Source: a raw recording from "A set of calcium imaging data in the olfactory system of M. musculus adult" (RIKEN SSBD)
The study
In vivo two-photon GCaMP imaging at several stages of the adult mouse olfactory system, comparing activity during nasal airflow (natural breathing, artificial sniffing or continuous flow) and during odors at several dilutions.

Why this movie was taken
It is one trial of a concentration series (benzaldehyde and valeraldehyde at several dilutions, plus blanks) in a living, tracheotomized mouse. Filmed are olfactory bulb mitral/tufted cells expressing the calcium sensor GCaMP3, inferred to be their dendrites in glomeruli. The odor, benzaldehyde 1:300, is inferred from the file label. Artificial sniffing, one cycle per 0.6 s (inferred). Stimulus times are not recorded; onset near 55 s is inferred from other sampled trials, and the offset is unknown. Both panels show the same 509 x 24 µm strip, 0.66 µm per displayed pixel. Top: gray fluorescence, fixed contrast, lightly smoothed. Bottom: dF/F against the mean of 48-53 s: black no change, red +30%, yellow +80%, white +150% or more, blue -25%, cyan -50%; blurred 4 µm, detector offset not subtracted. 207 frames, 0.106 s apart, each the mean of 3 scans, cover 48.0-69.8 s of a 73 s recording. No motion or bleaching correction, so movement or focus shifts can mimic signal.

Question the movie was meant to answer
Does fluorescence along the strip change during the trial, and if so where, when, in which direction, and with any relation to the sniff cycle?

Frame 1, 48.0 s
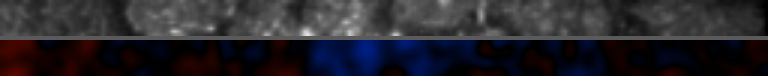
Mitral and tufted cells, the output neurons of the olfactory bulb, each send an apical dendrite into a glomerulus, where axons of sensory neurons sharing one odorant receptor release glutamate onto them. GCaMP3 reports calcium entering these dendrites during synaptic input and spiking, with onsets of tens to hundreds of milliseconds and a slower decay. The strip probably cuts several neighbouring glomeruli: patches of finely textured, GCaMP3-filled neuropil are separated by dim gaps, likely periglomerular cell bodies, glia or vessels lacking sensor. Because the mouse breathes through a tracheotomy, artificial sniffs alone draw air through the nose, and in other work airflow by itself drives some glomeruli, since sensory neurons also respond to mechanical stimulation. Benzaldehyde should add a receptor-specific input, while periglomerular and granule cells can inhibit the outputs, so calcium could rise in some glomeruli and fall in others.

The network is now in its pre-odor state. Calcium signal sits modestly below the baseline mean in a mid-strip glomerulus and its neighbour, and slightly above it at one end of the strip, with little deviation elsewhere. This patchiness probably reflects ongoing or sniff-driven activity differing between glomeruli, but one frame cannot assign a sniff phase or exclude a small focus shift.

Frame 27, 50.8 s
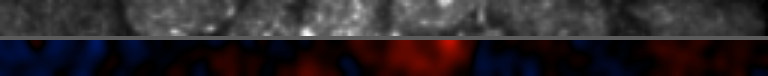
Before odor, the mitral and tufted dendrites pulse once per 0.6 s, and neighbouring glomeruli keep different phases, with no sustained rise or fall. Calcium in the mid-strip glomerulus swings between about -10% and +10%, peaking near 48.2, 48.9, 49.4, 50.1 and 50.7 s. Its neighbour follows by well under 0.1 s and has its two largest pulses, about +15% and +11%, at 50.1 and 50.8 s. The large rounded glomerulus leads the mid-strip one by about 0.15 s. The dim-end glomerulus is weaker and almost exactly opposite, while the glomerulus between the mid-strip and large rounded ones shows no clear pulse.

A period matching the artificial sniff supports airflow as the driver; in other work, sensory neurons and mitral/tufted cells lock to breathing without odor, at cell-type-specific phases (PMC7378796). Dendrites within one glomerulus share sensory input and are electrically coupled, which probably keeps them together, while receptor-specific airflow sensitivity and inhibition may set the offsets between glomeruli. Opposite phases across borders, with the neuropil shifting sideways by only about 0.1 µm, make uniform tissue movement an unlikely cause.

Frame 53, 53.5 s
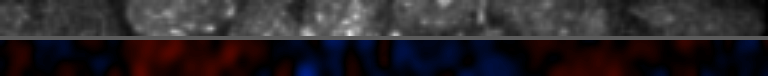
The mitral and tufted dendrites are still in their pre-odor sniff rhythm, with no net rise. The mid-strip glomerulus keeps a pulse every 0.6 s, peaking near 51.3, 51.9, 52.5 and 53.1 s at up to about +13%, and its neighbour peaks just after it each time. The neighbour's pulses ride on a slightly lower level, with troughs near -8 to -10% at 52.2 and 52.9 s. The large rounded glomerulus again peaks 0.15-0.2 s ahead, at 51.1, 51.7, 52.3, 52.9 and 53.5 s, and the dim-end glomerulus stays nearly opposite to the mid-strip one.

The same order repeats in every cycle, so each glomerulus appears to have its own preferred sniff phase, probably through differing mechanosensitivity of its sensory input and local inhibition. Slower drift of the pulse floor, as in the neighbour, may reflect changing network tone or small focus change. The strip is at steady state, which gives a firm baseline for the odor.

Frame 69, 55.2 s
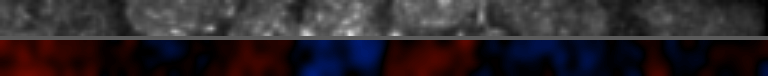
The mitral and tufted dendrites still follow the sniff, and a first hint of benzaldehyde may be appearing at the very end. Calcium in the large rounded glomerulus peaks at 53.5, 54.1 and 54.7 s and is lower between. The mid-strip glomerulus peaks at 53.7, 54.3 and 54.9 s, reaching about +10 to +14%, and falls to about -6% at 55.2 s, on schedule.

The neighbour has so far risen and fallen with the mid-strip glomerulus, but at 55.2 s it stands at about +7% when its rhythm predicts a trough. The glomerulus between the mid-strip and large rounded ones, which has no sniff rhythm of its own, has been about +5 to +7% since 55.0 s. Either could be the first odor-driven calcium, although both values remain within the pre-odor range. The dim-end rise to about +6% at 55.2 s is its normal sniff peak. Swings of this size within 0.3 s are within reach of GCaMP3, whose calcium-unbinding half-time is about 0.13 s at body temperature (PMC4630588), so movement need not be invoked.

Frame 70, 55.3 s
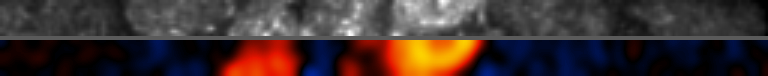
The mitral and tufted dendrites of two glomeruli now probably begin their benzaldehyde response. Within about 0.1 s, calcium in the neighbouring glomerulus jumps from about +7% to nearly +60%, well beyond the pre-odor swings of about 15%. The glomerulus between the mid-strip and large rounded ones climbs from about +5% to +30%. Both brighten directly in GCaMP3 fluorescence with their neuropil texture in place, and most other glomeruli stay near or slightly below baseline, so a focus shift is unlikely; nothing comparable happens at this time in the blank trial of this series.

Onset close to the inferred 55 s fits the first odor-laden inhalation: sensory neurons whose receptors bind benzaldehyde probably fire together, and their glutamate drives calcium into the dendrites they contact. The mid-strip glomerulus divides, with the side facing its strongly active neighbour above baseline and the other slightly below. Both sides had shared one sniff rhythm, so this may be one glomerulus with some dendrites overlapping the neighbour's, rather than two glomeruli. The neighbour's off-phase rise at 55.2 s now looks like the foot of this response. Whether it persists beyond one sniff is still open.

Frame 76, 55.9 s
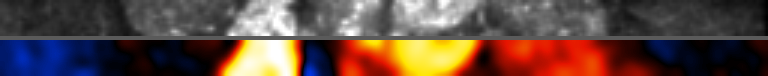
Benzaldehyde is now recruiting mitral and tufted dendrites in sequence. In the glomerulus between the mid-strip and large rounded ones, calcium overtakes the earlier leader, passing +110% by 55.5 s and reaching about +130% on average, nearly +150% in places, by 55.8 s. The neighbouring glomerulus levels off at about +105%, then eases to +90%. Both stay high for a full 0.6 s, probably through sustained input plus GCaMP3 decay.

Just beyond the neighbour, another glomerulus stays slightly below baseline until 55.7 s, then rises across its width to about +29% by 55.9 s. This delay of roughly one sniff suggests its sensory neurons bind benzaldehyde more weakly and need a second inhalation, though later firing within the first sniff or release from inhibition could also explain it.

The mid-strip split persists: the side facing the neighbour holds about +25%, higher only near the shared border, with the neighbour's time course, while the far side stays about 5% below baseline and loses most of its sniff pulse. The dim-end glomerulus falls to about -10% and its sniff peak is cut down. Similar falls occur at this time in the other odor trials of the series but not in the blank, so odor-linked inhibition or reduced input is more likely than a sniff-phase dip.

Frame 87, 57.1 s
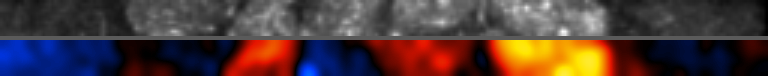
The benzaldehyde response is shifting from the early glomeruli to the late one. In the strongest responder, mitral and tufted dendrites hold above +100% until about 56.5 s, then fall to roughly +28% by 57.1 s; the neighbouring glomerulus drops earlier, to +65% at 56.3 s and +20% at 57.1 s. These falls suggest that excitation is fading, perhaps through sensory adaptation or periglomerular inhibition of the axon terminals and dendrites.

The late glomerulus instead builds sniff by sniff: it peaks at about +39% at 56.0 s and +64% at 56.6 s, dips to +34% at 56.9 s and is back at +67% by 57.1 s. Its continued rise argues against odor loss as the cause of the early decline. In other work, glutamate input to mitral/tufted dendrites can either facilitate or adapt over successive inhalations, depending on odor and glomerulus (PMC8059884), which could cover both patterns here.

The large rounded glomerulus fires two pulses above its usual range, about +20% at 56.3 s and +12% at 56.9 s, then stops, so a weak, brief odor drive reaches it too. The mid-strip glomerulus loses its odor-side rise and lies mostly below baseline. The dim-end glomerulus has stayed near -10% with its sniff pulse flattened, favouring sustained inhibition or reduced input.

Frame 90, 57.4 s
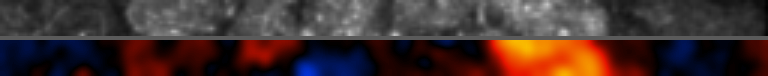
Benzaldehyde-driven calcium is now draining from the early glomeruli, leaving the late one dominant. In the neighbouring glomerulus, mitral and tufted dendrites go from about +20% to +10% by 57.2 s and lie near baseline by 57.4 s, while the strongest responder falls from about +28% to +9%. Input has probably dropped below what sustains the response, and the smooth decline suits GCaMP3 releasing calcium without new drive.

The late glomerulus peaks at about +71% at 57.2 s, then drops to roughly +47%. This is about 0.5 s after its 56.9 s dip, so it is probably heading into a sniff-phase trough rather than a lasting decline.

Calcium in the dim-end glomerulus comes up from about -12% to -2%. This may be its next sniff peak re-emerging rather than lasting recovery; one rise cannot show that inhibition has lifted. A thin process, probably a dendrite, becomes visible there as the surrounding neuropil dims, though a slight focus shift could also reveal it. The mid-strip glomerulus stays suppressed at about -7%, most deeply beside the strongest responder.

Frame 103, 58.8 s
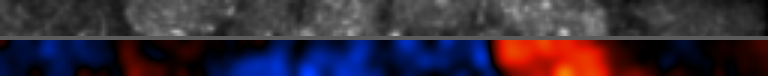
The late glomerulus is now the only one still strongly driven by benzaldehyde, and its mitral and tufted dendrites pulse with the sniff. Their calcium peaks near +68% at 57.8 s and +59% at 58.4 s, with troughs near +30% at 57.5, 58.1 and 58.7 s. This spacing supports the idea that the 57.4 s drop led into a sniff-phase trough, and the lower second peak may mark the start of slow decline. The large rounded glomerulus keeps its weak pre-odor-like swings, roughly opposite in phase.

The two early responders do not simply return to rest: calcium in the strongest falls through baseline near 57.8 s to about -10% by 58.4 s, and its neighbour reaches about -9% by 58.6 s. With the mid-strip glomerulus, which still pulses weakly around -12%, they now form a contiguous group below baseline. Adapted sensory input or periglomerular inhibition probably causes this undershoot. The dim-end glomerulus regains a full sniff pulse, between about -10% and +2%, but around a mean still below baseline, so its suppression has weakened rather than ended. A drop below baseline after the early response is absent from the blank trial, which makes focus drift a weaker explanation.

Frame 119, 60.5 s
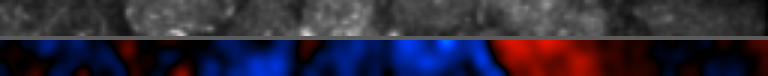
The late glomerulus remains the only one strongly driven, and its mitral and tufted dendrites still pulse at the sniff rate while the odor response weakens. Calcium peaks near +49% at 59.0 s, +45% at 59.6 s and +38% at 60.2 s; troughs fall from about +28% at 58.7 s to +15% by 60.5 s. Excitation per sniff, and the calcium carried over between sniffs, is probably declining through adaptation or inhibition.

The early responders stay suppressed through three sniffs. The neighbour deepens to about -15% and the strongest responder holds near -12%, while the mid-strip glomerulus recovers partly at its sniff peaks by 60.4 s. The neighbour has also lost almost all of its own sniff rhythm, which before odor was about 14% from trough to peak. This favours adapted or reduced sensory input, which would remove airflow drive as well; in other work, suppressed calcium in these dendrites usually accompanies reduced glutamate input (PMC8059884). The strongest responder had no sniff rhythm to lose.

The late glomerulus's pulses are probably real: falls within 0.2-0.3 s are compatible with GCaMP3 unbinding (PMC4630588), and sideways movement at the sniff rate is only about 0.1 µm, although focus movement is not measured.

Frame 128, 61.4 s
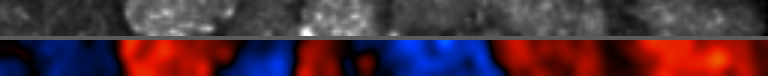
Mitral and tufted dendrites in glomeruli that benzaldehyde had barely driven now switch on together, as the late glomerulus's pulse shrinks. Between 61.1 and 61.4 s, calcium in the large rounded glomerulus jumps from about -2% to +23%, and in the glomerulus beyond the late one from baseline to +27%. The mid-strip glomerulus rises to about +17% on the side away from the neighbour and barely above baseline on the other, opposite to its early odor-side rise, so its two sides differ in input or in overlap with the suppressed neighbour.

The late glomerulus peaks at about +38% at 60.8 s, falls to +14% at 61.1 s, makes only a small pulse to about +22% at 61.3 s and is at +16% by 61.4 s. The early responders remain near -12 and -17%, so uniform focus drift is unlikely.

This pattern probably marks odor offset, with inhibition lifting and airflow-driven input rebounding in weakly tuned glomeruli. Activity switches at about 61-62 s in the other odor trials too, and a mild mid-strip rise in the blank ends then, which fits a stimulus line closing about 6 s after onset, although no stimulus record confirms it. Whether the burst repeats with the sniff is still open.

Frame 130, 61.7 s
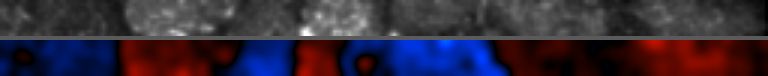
The burst in the weakly driven glomeruli is brief: their mitral and tufted dendrites already lose much of the new calcium within about 0.2 s. The large rounded glomerulus falls from about +23% to +9%, and the one beyond the late glomerulus from +27% to +12%. This resembles a sniff-driven pulse rather than sustained recruitment, and the speed is within reach of GCaMP3. The mid-strip glomerulus peaks at about +19% at 61.5-61.6 s on the side away from its neighbour and then eases to +13%, trailing the large rounded one by 0.1-0.2 s as it did before odor, so each glomerulus seems to resume its own sniff phase.

The late glomerulus drops further, from about +16% to +4%, its lowest level since it joined the response. Its benzaldehyde-driven excitation is therefore probably ending, through odor removal. The early responders remain near -13 and -17%, so their suppression outlasts the drive to the late glomerulus. A repeat pulse near 62.0 s would favour returning airflow-driven input.

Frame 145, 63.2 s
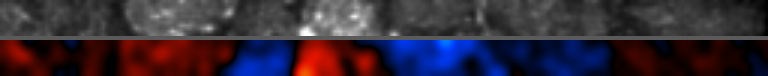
The network now appears to be leaving the odor-driven state: the late glomerulus falls silent while weakly tuned ones follow the sniff. Calcium in its mitral and tufted dendrites reaches baseline by 61.9 s and then about -7%, with its pulse gone, so it joins the still-suppressed early responders. Excitation followed by undershoot therefore occurs in all three, which suggests that strong drive leaves behind adapted sensory input or inhibition.

The predicted repeat near 62.0 s appears in the large rounded glomerulus, at about +28%, followed by weaker pulses of +22% at 62.6 s and +14% at 63.1 s. This is sniff-paced rebound that fades over several cycles. The glomerulus beyond the late one makes one more pulse of about +17% at 61.8 s and decays to near baseline, so its rebound is briefer.

The mid-strip glomerulus pulses on every sniff, near +22% at 62.1 and 62.7 s and rising past +25% at 63.2 s on the side facing the strongest responder, already larger than before odor. The dim-end glomerulus, low since odor onset, crosses to about +3 to +6%. The same reversal at this time occurs in the other odor trials but not in the blank, which fits release from odor-linked suppression.

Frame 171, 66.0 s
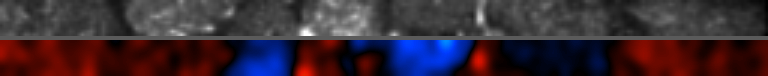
Benzaldehyde excitation has ended, and the network settles into uneven after-effects with a clear sniff rhythm on top. Mitral and tufted dendrites of the two early responders stay near -13% and -18%, about eight seconds after their calcium first undershot. The late glomerulus instead recovers from about -7% to -2%. Adapted sensory input or lasting inhibition probably fades at different rates. The blank shows no such undershoot, and after benzaldehyde 1:900 the neighbour resumes sniff pulses at about this time, so the suppression is more likely physiological than drift.

The mid-strip glomerulus pulses every 0.6 s, peaking at about +30 to +36% at 63.3, 63.9, 64.5, 65.1 and 65.7 s beside the strongest responder, with troughs of +5 to +13%. Both its floor and its pulse, now about 21% from trough to peak against 15% before odor, have grown. The large rounded glomerulus pulses to about +12% and still leads.

The glomerulus beyond the late one begins to pulse with the mid-strip one, reaching about +14% at 65.1 and 65.7 s. The dim-end glomerulus climbs to about +10%, again beyond its pre-odor level. A thin process between the neighbour and late glomerulus also brightens; this recurs in the other odor trials, so it could be activity, although a local focus shift is not excluded.

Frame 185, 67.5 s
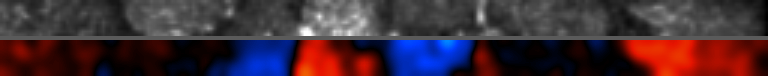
After odor, weakly tuned glomeruli return to airflow-driven activity with larger pulses. Calcium in mitral and tufted dendrites beyond the late glomerulus reaches about +22% at 66.2 s, +21% at 66.9 s and +25% at 67.5 s, with levels near +9% between, once per 0.6 s sniff. The mid-strip glomerulus peaks at the same times, near +30%, so both share a preferred phase, as they nearly did before odor. The 61.4 s burst falls close to this phase too, consistent with an early sniff-driven pulse. Before odor the glomerulus beyond the late one pulsed by only about 4%, so its responsiveness has grown.

The large rounded glomerulus stays weaker and out of step, peaking at about +10 to +13% at 66.1, 66.7 and 67.3 s, so it leads by 0.15-0.2 s. The early responders remain near -13% and -18%, and the late one sits around baseline. The neighbour, which pulsed by about 14% before odor, now barely pulses at all, while the strongest responder never showed a clear rhythm. Strong drive thus seems to leave reduced airflow responsiveness in the neighbour, through adaptation or inhibition.

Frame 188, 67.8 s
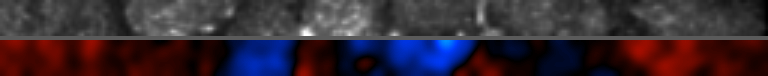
The network passes through the falling phase of one sniff, and glomeruli shed calcium together. In the mid-strip glomerulus, mitral and tufted dendrites drop from about +29% at 67.5 s to +6% by 67.8 s beside the strongest responder, and from +12% to slightly below baseline on the side facing the neighbour. The glomerulus beyond the late one falls from about +25% to +11%, consistent with sniff pulses on a raised floor. Both falls are within the speed of GCaMP3, so they can follow calcium leaving the dendrites once inhalation-driven input ends.

The large rounded glomerulus is slightly below baseline at 67.6-67.7 s, then rises to about +5% at 67.8 s while the mid-strip one is still low. This fits its earlier peaks about 0.6 s apart and supports the idea that it leads, probably through receptor-specific airflow input and local inhibition. The dim-end glomerulus, still about 10% above its pre-odor level, peaks at 67.7 s, again nearly opposite to the mid-strip one. The early responders stay near -14% and -16%, showing almost no sniff modulation.

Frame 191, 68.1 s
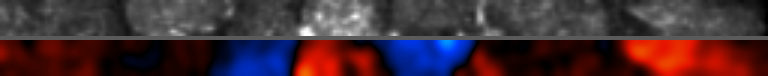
The next sniff probably drives the mid-strip glomerulus and the one beyond the late glomerulus again, on schedule. Their mitral and tufted dendrites gain calcium together, mostly between 67.9 and 68.1 s: the mid-strip side facing the strongest responder climbs from about +6% to +27%, and the glomerulus beyond the late one from +11% to about +24%. This adds a fourth peak to those at 66.2, 66.9 and 67.5 s, supporting airflow-driven input at a shared sniff phase.

In the mid-strip glomerulus, the side facing the neighbour follows more weakly, from slightly below baseline to about +13%, so the two sides may differ in input strength while sharing timing, as they did before odor.

Calcium in the large rounded glomerulus is highest, near +8%, at 67.9 s and back around baseline by 68.1 s, again leading. The late glomerulus makes a small rise, to about +4 to +7%, its first clear one above baseline since its odor response ended. The early responders stay near -14% and -16% beside these rising glomeruli, which argues against uniform focus drift and fits lasting inhibition or adapted sensory input.

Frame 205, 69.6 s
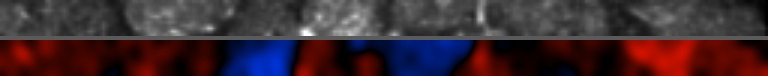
Airflow-driven activity continues for two more sniffs, with benzaldehyde's after-effects still underneath. In the glomerulus beyond the late one, mitral and tufted dendrites reach about +27% at 68.6 s and +36% at 69.3 s, falling to about +12 to +16% between and by 69.6 s. The mid-strip glomerulus pulses with it on both sides, near +29 to +32% beside the strongest responder. Together with the peaks since 66.2 s, this extends the shared rhythm to six sniffs, with growing pulses beyond the late glomerulus.

The large rounded glomerulus stays weaker and earlier: it peaks at about +9% at 69.1 s, while those two are still rising, and is below baseline by 69.4 s as they begin to fall. A constant lead supports different phases of airflow input or inhibition over uniform movement.

The late glomerulus now pulses in phase with them to about +9 to +11%, above its pre-odor peaks, so its airflow response has returned. The strongest responder remains near -14%, more than eleven seconds after its undershoot. The neighbour lightens from about -16% to -9% at 69.6 s, half a cycle from its pre-odor phase. In three other odor trials of this series its returning pulses take that same shifted phase, so this may be its first recovering sniff response, although one pulse is weak evidence.

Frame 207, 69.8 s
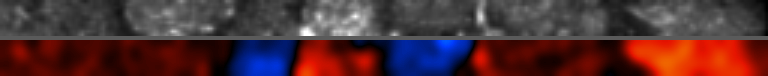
The shared sniff phase returns. Mitral and tufted dendrites beyond the late glomerulus rise from about +16% to +35% within 0.2 s, across the whole width and most strongly on the half nearer the late glomerulus. The mid-strip glomerulus rises with them, from about +10% to +24% beside the strongest responder, mainly between 69.7 and 69.8 s. This is the seventh rise since 66.2 s, averaging 0.6 s apart, so airflow-driven input remains likely, although the peak may still be ahead.

The large rounded glomerulus gains calcium slightly earlier, reaching about +10% at 69.7 s and then easing, so it again leads. The late glomerulus climbs to about +9%, which supports recovered airflow responsiveness.

The neighbour slips back from about -9% to -13%, so its lightening at 69.6 s was brief: either a first small sniff pulse or a fluctuation, not a return to baseline. The strongest responder stays near -14%. Both early responders end the sequence below baseline between rising glomeruli. Adapted sensory input or lasting inhibition could explain this; the blank trial keeps both glomeruli close to baseline at the same times, so drift alone is unlikely.

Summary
Mitral and tufted cells receive sensory input in glomeruli, each dedicated to one odorant receptor, and GCaMP3 reports calcium in what are probably their dendrites there. Before odor (48-55 s), most glomeruli pulsed every 0.60 s, by about 4-16% from trough to peak and at fixed, different phases. At 55.3 s two glomeruli flanking the mid-strip one jumped abruptly, reaching about +130% and +105%. A third began rising at about 55.8 s, built up sniff by sniff to about +70% at 57.2 s and outlasted them, pulsing as it weakened. The large rounded glomerulus gave two brief pulses at 56.3-56.9 s, and the dim-end and mid-strip glomeruli were suppressed. By 58.4-58.6 s the early responders had fallen below baseline, and they stayed near -10 to -18% to the end. At about 61.2 s weakly driven glomeruli burst as the late one lost its drive, probably marking odor offset; the late one dipped to about -7% and then recovered. Afterwards the mid-strip, dim-end and beyond-late glomeruli rose above their pre-odor levels. Receptor tuning probably sets who is excited, while adaptation and inhibition shape the decline and after-effects.

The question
Yes: fluorescence changes in place, time and sign. Strong rises occupy two glomeruli from 55.3 s and a third from about 55.8 s (55.9 s frame). Decreases appear at the dim end and in part of the mid-strip glomerulus from about 55.5 s and in the early responders from about 58 s (60.5, 67.5 and 69.8 s), while other glomeruli rise late. The relation to a 0.60 s cycle is clear: it paces most glomeruli before odor, the late glomerulus during its response, and the mid-strip, large rounded and beyond-late glomeruli afterwards. No sniff trace exists, so calling it the sniff rests on the inferred period; sideways movement at that rate is only about 0.1 µm, but focus movement is not measured. The strong responses and long undershoots are absent from the blank trial and recur with benzaldehyde 1:900, which supports benzaldehyde as the cause. The same glomeruli also answer valeraldehyde, so they are not selective for it. The blank does show a mild mid-strip rise between about 55 and 61.6 s, so the stimulus line itself has some effect.

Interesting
1. Excitation turns into suppression lasting over eleven seconds in the early responders, while the late glomerulus recovers. The neighbour also loses its sniff rhythm, from about 14% to 1%. In other trials the rhythm returns half a cycle later than before. Strong drive may leave adapted sensory axons; in other work such habituation is largely peripheral (PMC4585128) and suppressed dendritic calcium usually accompanies reduced glutamate (PMC8059884). Prolonged inhibition remains possible. Confidence is fairly high that the effect is real, low for its cause. Test with a calcium-independent reference label, imaging of sensory axons and local GABA receptor block.

2. The third glomerulus starts about 0.6 s, one sniff, late and grows over three sniffs as the others fall. Its receptor may bind benzaldehyde weakly, or its input may facilitate. The same delay and order appear at 1:900, but its cause is uncertain. Test with recorded sniffs and with imaging of sensory axons.

3. Sniff pulses after odor are stronger than before: from about 15% to 21% in the mid-strip glomerulus and from about 4% to 18% by the end in the one beyond the late responder. The dim-end glomerulus reverses from about -10% to +10%. Both recur with benzaldehyde 1:900 and not in the blank. This could be rebound from lateral inhibition. The large rounded glomerulus leads the mid-strip one by 0.15-0.2 s before and after odor, so preferred phase survives there. Confidence is moderate, since focus change could contribute. Test by varying sniff rate, stopping airflow and repeating motion-corrected trials.

